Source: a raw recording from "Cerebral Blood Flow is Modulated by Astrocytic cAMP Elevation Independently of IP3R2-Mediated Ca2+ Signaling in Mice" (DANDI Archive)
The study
The authors ask whether a rise in cAMP in mouse cortical astrocytes changes blood vessel diameter, and whether that needs calcium release through IP3 receptor type 2 (IP3R2). bPAC, a bacterial enzyme that makes cAMP under blue light, is expressed in astrocytes by AAV. Controls, IP3R2 knockouts, startle and whisker stimulation serve as comparisons.

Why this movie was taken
It is one of many recordings of bPAC mice given blue light, here an awake male IP3R2 wild-type, 15 weeks old. It was not chosen for what it shows and may be uneventful. Somatosensory cortex is seen from above with a one-photon macroscope. Astrocytes carry Pink Flamindo, which brightens as cAMP rises; vessels are dark and single cells are not resolved. Left: fluorescence. Right: smoothed brightness change from the first 18 s (mid-grey none, white brighter, black dimmer; -12% to +12%). Blue light is on from 18.9 to 19.9 s; the even flash then is light leaking into the camera. The clip runs from 0 to 119.2 s in 150 frames, each averaging 4 raw frames (about 0.8 s). Scale not recorded. Motion and bleaching are uncorrected; blood volume, movement and bleaching also change brightness.

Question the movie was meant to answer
Does the astrocyte cAMP signal, or the appearance of the vessels, change after a 1 s blue-light pulse, and if so where, when and for how long?

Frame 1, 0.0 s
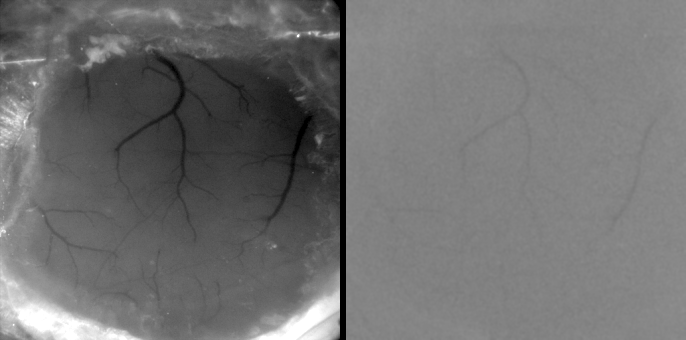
Astrocytes tile this cortex and wrap its vessels with endfeet, so they sit between neurons and the smooth muscle and pericytes that set vessel diameter. They normally make cAMP through their own adenylyl cyclases, for instance when noradrenaline acts on beta-adrenergic receptors, and phosphodiesterases break it down. Here bPAC lets a blue pulse make cAMP directly in astrocytes, bypassing those receptors. Because this mouse is IP3R2 wild-type, calcium release from astrocyte stores remains available as a possible step between cAMP and the vessel wall.

Before the pulse, the astrocytes appear to be at resting cAMP: Pink Flamindo gives a diffuse glow, pooled from many unresolved cells, and the change map is almost uniformly mid-grey. The branching pial vessels are filled with blood, whose haemoglobin absorbs light and makes them dark. The larger trunks are also faintly darker than their baseline average, so they may hold slightly more blood at this moment, as vessel tone fluctuates in an awake animal, though a small tissue shift could do the same. One frame cannot separate these, nor firmly tell arteries from veins. A true cAMP rise should brighten the tissue between vessels and outlast the flash; dilation should widen or darken vessels.

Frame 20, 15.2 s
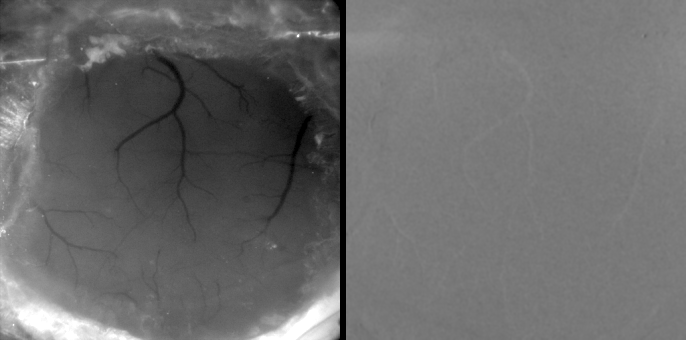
The astrocytes stay at resting cAMP through this pre-pulse stretch: no patch of tissue between the vessels brightens. The whole cortex lifts briefly by about half a percent at 4.0 s and then drifts down, ending roughly a percent below where it began. Bone and tissue beyond the window drift down by a similar amount, so this is a field-wide loss, such as bleaching or a change in illumination, rather than a fall in astrocyte cAMP. It is the baseline for judging any later rise.

The vessel signal fluctuates around its resting level. The trunks' initial darkening is gone by about 2 s, and by 15.2 s the same trunks, in separate vessel trees, are faintly brighter than baseline. They may hold slightly less blood, through the spontaneous waxing and waning of arterial tone known in awake cortex. However, the trunks do not visibly narrow, and the cortex has just begun to shift slightly relative to the bone, so a body movement is probably involved. Vessel changes this small after the pulse will therefore mean little.

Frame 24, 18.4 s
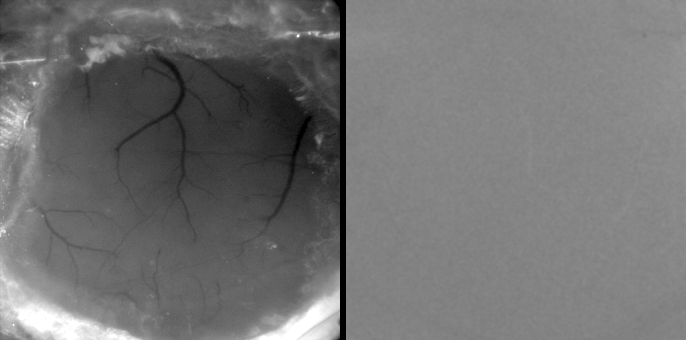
The vessels go through a short, reversible fluctuation before any blue-light effect can be claimed. At 16.0 to 16.8 s the trunks and branches of separate vessel trees brighten together, fade by 17.6 s, and are almost back to baseline at 18.4 s. They lose about a seventh of their contrast against the tissue without narrowing or widening clearly. Blur that strong should broaden the thin branches, so focus alone does not explain it. Less blood in the light path fits better, perhaps because a body movement changes venous pressure or presses the vessels flatter: the cortex shifts slightly relative to the bone at the same time. Tissue outside the window brightens too, so part of the change is field-wide.

No patch of astrocytes shows a local cAMP rise. The general Pink Flamindo level shifts by about a percent, up at 16.8 s, down at 17.6 s and up evenly at 18.4 s. Bleaching cannot reverse like this, and cAMP would not rise and fall as evenly over cortex and bone, so these steps are probably field-wide fluctuations of movement or illumination.

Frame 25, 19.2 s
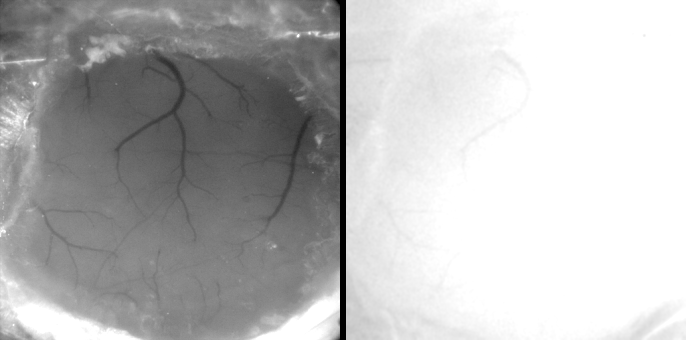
The blue pulse is now on, so bPAC in the astrocytes should be switching on. Its flavin-binding domain absorbs blue light and drives the attached cyclase to turn ATP into cAMP. In other work, bPAC stays active for several seconds or more after light ends, so cAMP could keep building once the pulse is over.

Pink Flamindo cannot report that yet. Brightness jumps across the whole field within one frame, including bone and tissue outside the window, and exceeds +12% over much of the cortex. That is leaked light, and its stronger side need not mark astrocytes making more cAMP.

The vessels keep their width and branching in the fluorescence image. Where the map is not saturated, the main trunk and a smaller tree gain proportionally less than the tissue beside them, probably because haemoglobin absorbs blue light strongly. This is therefore not evidence of dilation. The test is what remains after the light goes off.

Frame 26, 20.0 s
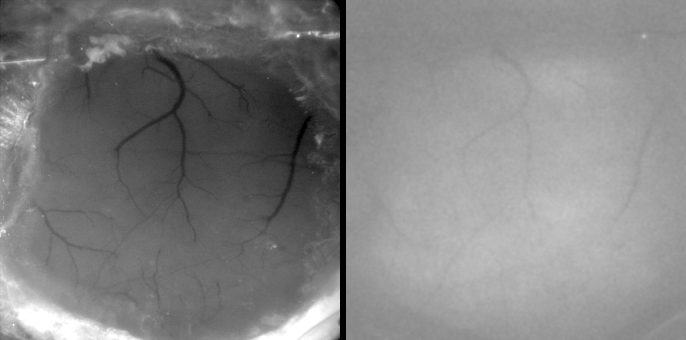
The astrocytes may be starting to build cAMP, but this frame cannot prove it. The flash has collapsed, and the cortex stays about 4 to 5% above baseline, roughly three times the rise of the surrounding bone and tissue. The remaining brightness is also arranged differently from the leak, which was strongest toward one side: it is broad within the window, with somewhat brighter areas beside the upper main trunk and in the lower cortex. Pink Flamindo therefore probably contributes, although the lift of 1 to 2% outside the window suggests that some leaked light is still averaged in.

A cAMP rise is one explanation. Another is that blue light itself transiently brightened the sensor, since related mApple-based sensors do this without their ligand. In one of them the effect faded within about a second (PMC11095934), and in cultured cells blue light alone changed Pink Flamindo little (PMC5544736). Such brightening should decay quickly, whereas bPAC still making cAMP should sustain or increase the signal.

The vessels keep their width. Their trunks look darker than neighbouring tissue in the map because they brighten less, by about 3 to 4%; they are well above their own baseline, so this is not evidence of dilation.

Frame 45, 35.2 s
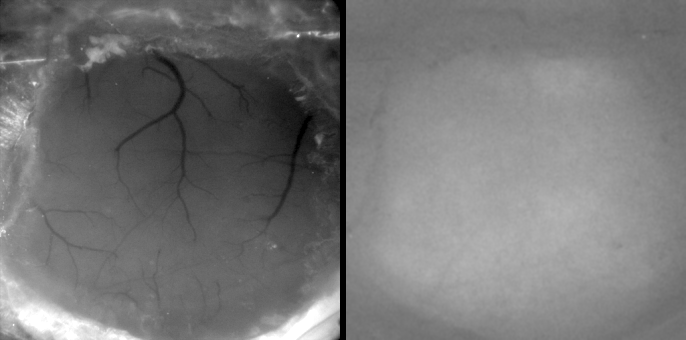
The astrocytes now probably hold raised cAMP. After leaked light has gone, Pink Flamindo over the cortex climbs by another percent or so to a maximum near 25 s. By 35.2 s its absolute level has fallen, from about 5% to 4% above baseline in the lower cortex and from about 4% to 2% in the upper cortex. Most bone and tissue around the window dim by a similar amount, however, so the margin of cortex over its surroundings has barely changed, at 3 to 5%. The brighter patches beside the upper main trunk and in the lower cortex persist, perhaps where expression or light was stronger.

A continued climb and then a plateau fit bPAC outlasting its pulse while phosphodiesterases roughly balance it; in neurons, a current driven by bPAC took about 10 s to fall by half after a brief flash (PMC8522238). A light-altered sensor, which should fade at once, explains this poorly, though no bPAC-free control is shown.

The vessels show no visible dilation or constriction, with widths within about 2% of their starting values. They stay faintly darker than the tissue, about half a percent in the main trunk, and fade only partly. A little more blood could do this, but so could brightening of the sensor-filled tissue beside vessels that contain none.

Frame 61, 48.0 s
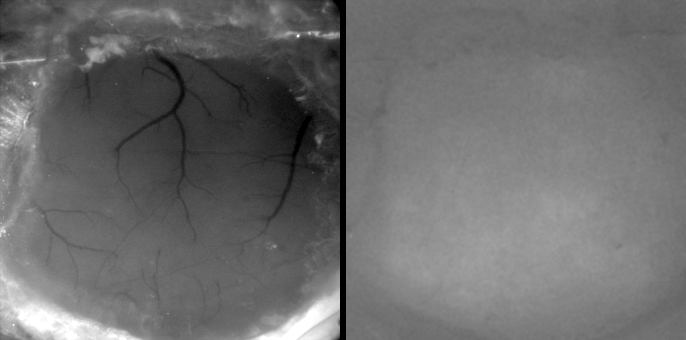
The astrocytes are probably leaving their cAMP plateau, as phosphodiesterases outpace a bPAC that is likely switching off. The margin of cortex over its surroundings holds until nearly 40 s and then shrinks, from about 5% to under 4% in the lower cortex and from about 3% to 1.5% in the upper cortex. In absolute terms, by 48.0 s Pink Flamindo is still about 2% above baseline in the lower cortex but already back at baseline in the upper cortex, whose patch beside the main trunk has faded too. Bone and surrounding tissue also dim, so part of the absolute fall is general, such as bleaching. Regional differences in expression, light or clearance could explain why the lower cortex holds its signal longest.

The vessels brighten together at 40.8 to 42.4 s and by 44.0 s are again faintly darker than the tissue, most so at 45.6 s. As before the pulse, they lose about a tenth of their contrast without narrowing, while the cortex shifts slightly and structures outside the window brighten. A body movement with a brief fall in blood in the vessels explains this better than cAMP.

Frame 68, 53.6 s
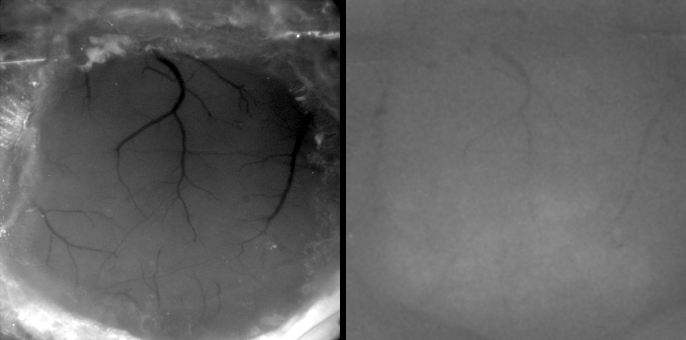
The vessels go through another brief swing, while the astrocytes' remaining cAMP signal fades. The trunks of separate vessel trees begin to brighten at 49.6 s, stand out clearly at 51.2 s, merge with tissue at 52.0 s and are slightly darker than it at 52.8 to 53.6 s. Less blood followed by a refill could do this: the vessels lose over a tenth of their contrast without narrowing, and the larger ones do not widen as blur would require. The same order about 10 s earlier would fit the slow vasomotion known in awake cortex. However, two cycles are few, a similar brightening preceded the pulse, and the cortex again shifts slightly, so a movement-driven change remains likely and a cAMP effect is not shown.

Pink Flamindo is now about 2% below baseline in the upper cortex and close to baseline in the lower cortex. Bone and surrounding tissue fall by 1 to 1.5% over the same few seconds, so most of this drop is field-wide rather than a loss of cAMP. The lower cortex still stands 2 to 3% above its surroundings, so some raised cAMP probably persists there.

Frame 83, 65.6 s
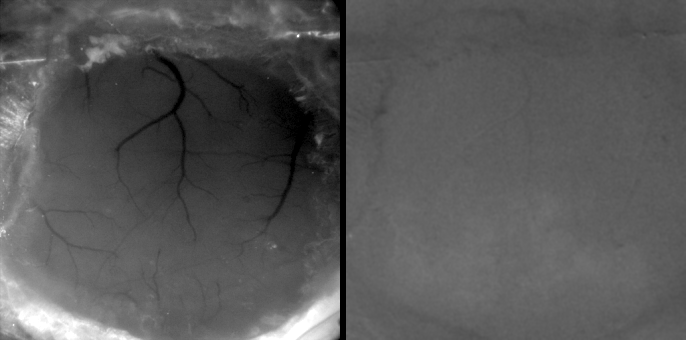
The astrocytes of the lower cortex are probably losing most of their remaining extra cAMP. Pink Flamindo there falls from baseline to about 2% below it, while bone and tissue around the window fall by only about 1%, so more than half of this loss is specific to the lower cortex. Its advantage over the upper cortex shrinks from about 2% to just over 1%, as expected if phosphodiesterases are clearing cAMP. The rest of the dimming is shared across the field, including an abrupt drop between 63.2 and 65.6 s, and is probably bleaching or illumination. A faint advantage persists, so a small residue of cAMP remains likely.

The vessels stay faintly darker than the tissue until about 59 s, then go through a third swing after the pulse, weaker than the last: at 62.4 to 63.2 s the trunks of separate trees brighten together, losing 6 to 9% of their contrast, and by 64.0 s they are faintly darker again. It follows the previous swing by about 12 s, so slow vasomotion remains possible, although the timing is loose and the whole field brightens with it. Vessel widths hold, so no delayed dilation or constriction is evident.

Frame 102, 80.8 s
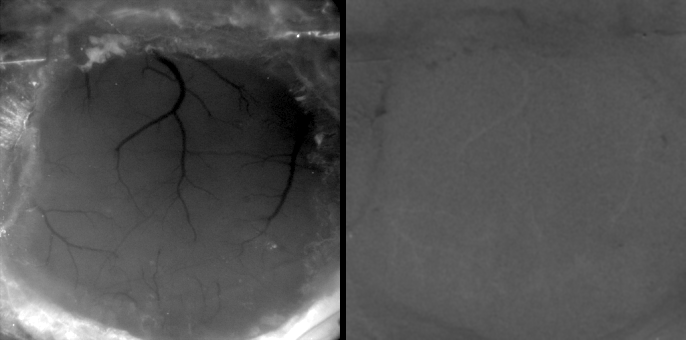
The astrocytes have probably cleared nearly all of the cAMP gained after the pulse. Pink Flamindo's advantage in the lower cortex, about 1% at 70.4 s, shrinks through 73.6 s and is almost gone by 80.8 s, leaving the cortex almost uniformly about 4% below baseline. The surrounding tissue is similarly low, so bleaching or another field-wide loss explains the level better than cAMP falling below rest. This places the end of the visible regional signal about a minute after the light, much longer than the brightening that blue light itself causes in a related sensor (PMC11095934).

The vessels go through another brief swing, becoming faintly brighter than the tissue at 76.0 s and most clearly at 76.8 s in every tree; only faint traces return by 80.8 s. They lose roughly a tenth of their contrast without narrowing and stay below their own baseline. The cortex shifts slightly just before, at 75.2 to 76.0 s, and tissue outside the window brightens with it, so a body movement probably lowers the blood in the vessels for a moment. This late, and with a similar swing before the pulse, it is no sign of a delayed response to cAMP.

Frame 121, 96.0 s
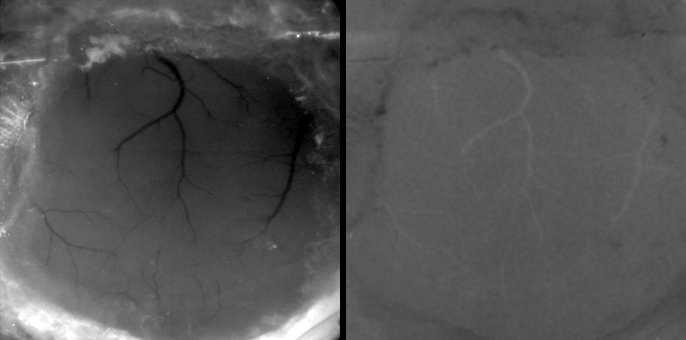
The pial vessels go through a longer, two-peaked swing, more than a minute after the light, with no sign of renewed cAMP production in the astrocytes. The vessels nearly blend into the tissue by 85.6 s and are only faint until 89.6 s. They then stand out in every tree at 91.2 to 92.0 s, weaken at 92.8 s, stand out again most strongly at 94.4 s and are fading by 96.0 s. Even then they remain below their own baseline, so they mainly regain light relative to the cortex.

The cortex shifts slightly relative to the bone with each peak, as expected of repeated body movement. The vessels lose about a tenth of their contrast without narrowing, which blur alone would not do, so they probably hold less blood in the light path, through pressure or slight flattening. Bone and tissue outside the window brighten too, so part of the change is field-wide. A similar swing preceded the pulse, which argues against a late cAMP effect.

Pink Flamindo lifts by 1 to 2% across the cortex with each peak, rather more in the upper cortex than the lower, then sinks again. Astrocyte cAMP is therefore probably still near rest.

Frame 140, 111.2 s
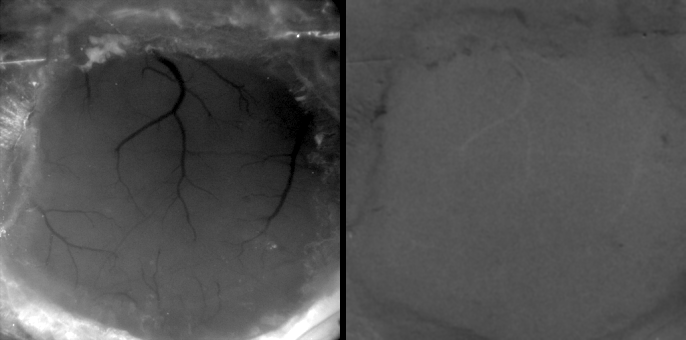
The pial vessels come out of one swing and pass through another, while the astrocytes show no renewed cAMP rise. The vessels are nearly level with tissue by 98.4 s, and only weak traces follow up to 108.8 s, about the size of resting flicker. At 109.6 to 110.4 s every vessel tree then brightens together, about as strongly as at 92 s, and by 111.2 s only weaker traces remain. The cortex shifts slightly relative to the bone as this begins, and tissue outside the window brightens too, so another body movement is the likely trigger. Most vessels lose contrast without clear narrowing, so blood may briefly be pushed out of the light path, but the event leaves no lasting dilation or constriction that this view can resolve.

Pink Flamindo stays about 4% below baseline and almost even across the cortex, without the lower-cortex advantage that marked the earlier response. It lifts by about a percent with the vessel swing and sinks again. The cortex stands slightly above the tissue beyond the upper window edge, but that tissue has simply darkened more, so this is not a cortical gain. cAMP is probably near rest, though bleaching prevents setting an absolute level.

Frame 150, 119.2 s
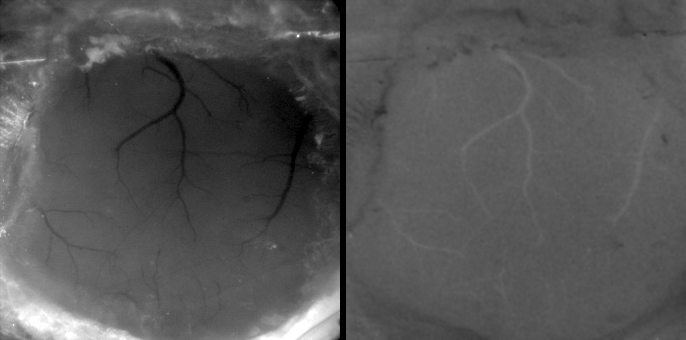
The pial vessels end the recording in another abrupt, field-wide swing, while the astrocytes show no renewed cAMP rise. The trunks stay nearly level with the tissue from 112.0 to 117.6 s, apart from flicker-sized traces, then every vessel tree stands out brighter at 118.4 and 119.2 s. The cortex shifts slightly at the same time, and tissue outside the window lifts too, so a body movement is the likely trigger. The thinner vessels lose roughly a tenth or more of their contrast without narrowing. Blur would widen them, and a little stray light, although it could lift the dark vessel-free cortex near the window edge, would take away only a percent or two of contrast. A brief fall in the blood they hold therefore remains the better reading. The clip ends before recovery can be seen.

Pink Flamindo lifts by about a percent across the cortex and stays 3 to 4% below baseline, without the lower-cortex advantage, as expected if cAMP remains near rest. Overall, the movie supports one probable astrocyte cAMP rise, lasting up to about a minute after the light, but no demonstrable vessel response to it.

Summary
Astrocytes wrap cortical vessels with endfeet, so a cAMP rise inside them could alter vessel tone. bPAC makes cAMP under blue light, Pink Flamindo reports it, and phosphodiesterases remove it. Until 18.4 s the astrocytes appeared to be at rest, with only percent-level, field-wide shifts and brief vessel swings. At 19.2 s leaked light swamped the signal. From 20.0 s the cortex stayed 2 to 5% above baseline, and its margin over surrounding bone and tissue grew until about 25 s and then held nearly level to almost 40 s, consistent with bPAC outlasting its pulse. By 48.0 s the upper cortex was back at baseline while the lower cortex was still about 2% above it, and the lower cortex lost nearly all its advantage by 80.8 s. The later uniform dimming probably reflects bleaching or illumination more than cAMP below rest. Pial vessels swung before and after the pulse, near 16, 41, 51, 63, 77, 92 to 95, 110 and 119 s, without clear width change.

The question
The movie answers this partly. Astrocyte cAMP probably rose across the exposed cortex after the pulse. The signal was visible from 20.0 s, reached its plateau near 25 s, held to almost 40 s, was residual at 48.0 s and almost gone by 80.8 s, so it lasted up to about a minute. Leaked light or a field-wide change cannot explain it all, because the cortex stayed above the surrounding tissue. Light-altered sensor is unlikely, because the signal grew after the flash and a related sensor recovers within about a second (PMC11095934), but no bPAC-free control is shown. A second recording of this mouse and one of an IP3R2 knockout show a similar rise and return. The vessels showed no demonstrable response: widths held within about 2% through the plateau, and the brightness swings resembled one at 16.0 to 16.8 s, before the light. Smaller or local diameter changes could be missed, and one wild-type recording cannot test IP3R2.

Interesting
1. The lower cortex kept its Pink Flamindo signal longer than the upper cortex (48.0 to about 73.6 s). It also gained more at first, so astrocytes there may have more bPAC, have received more light, or clear cAMP more slowly. I am fairly sure of the difference, not the cause. Test it by mapping expression and illumination, varying light dose and inhibiting phosphodiesterases.

2. Separate pial vessel trees brightened together in at least eight swings, one before the pulse. Most came with a small shift of the cortex relative to the bone, so body movement probably triggers them. The vessels lost about a tenth of their contrast without the widening that blur would cause, and more than stray light could remove, so blood may briefly leave the light path. I am sure of the swings and moderately confident of less blood. Pupil, locomotion and blood pressure records, with two-photon diameter measurements, would decide.

3. While the cAMP signal was high, the main trunk brightened about half a percent less than the tissue beside it, until nearly 40 s, with unchanged width. Slightly more blood could do this, or simply tissue gaining sensor light that vessels lack. Confidence in a vascular cause is low. A cAMP-insensitive fluorophore and reflectance imaging at a haemoglobin isosbestic wavelength could test this.

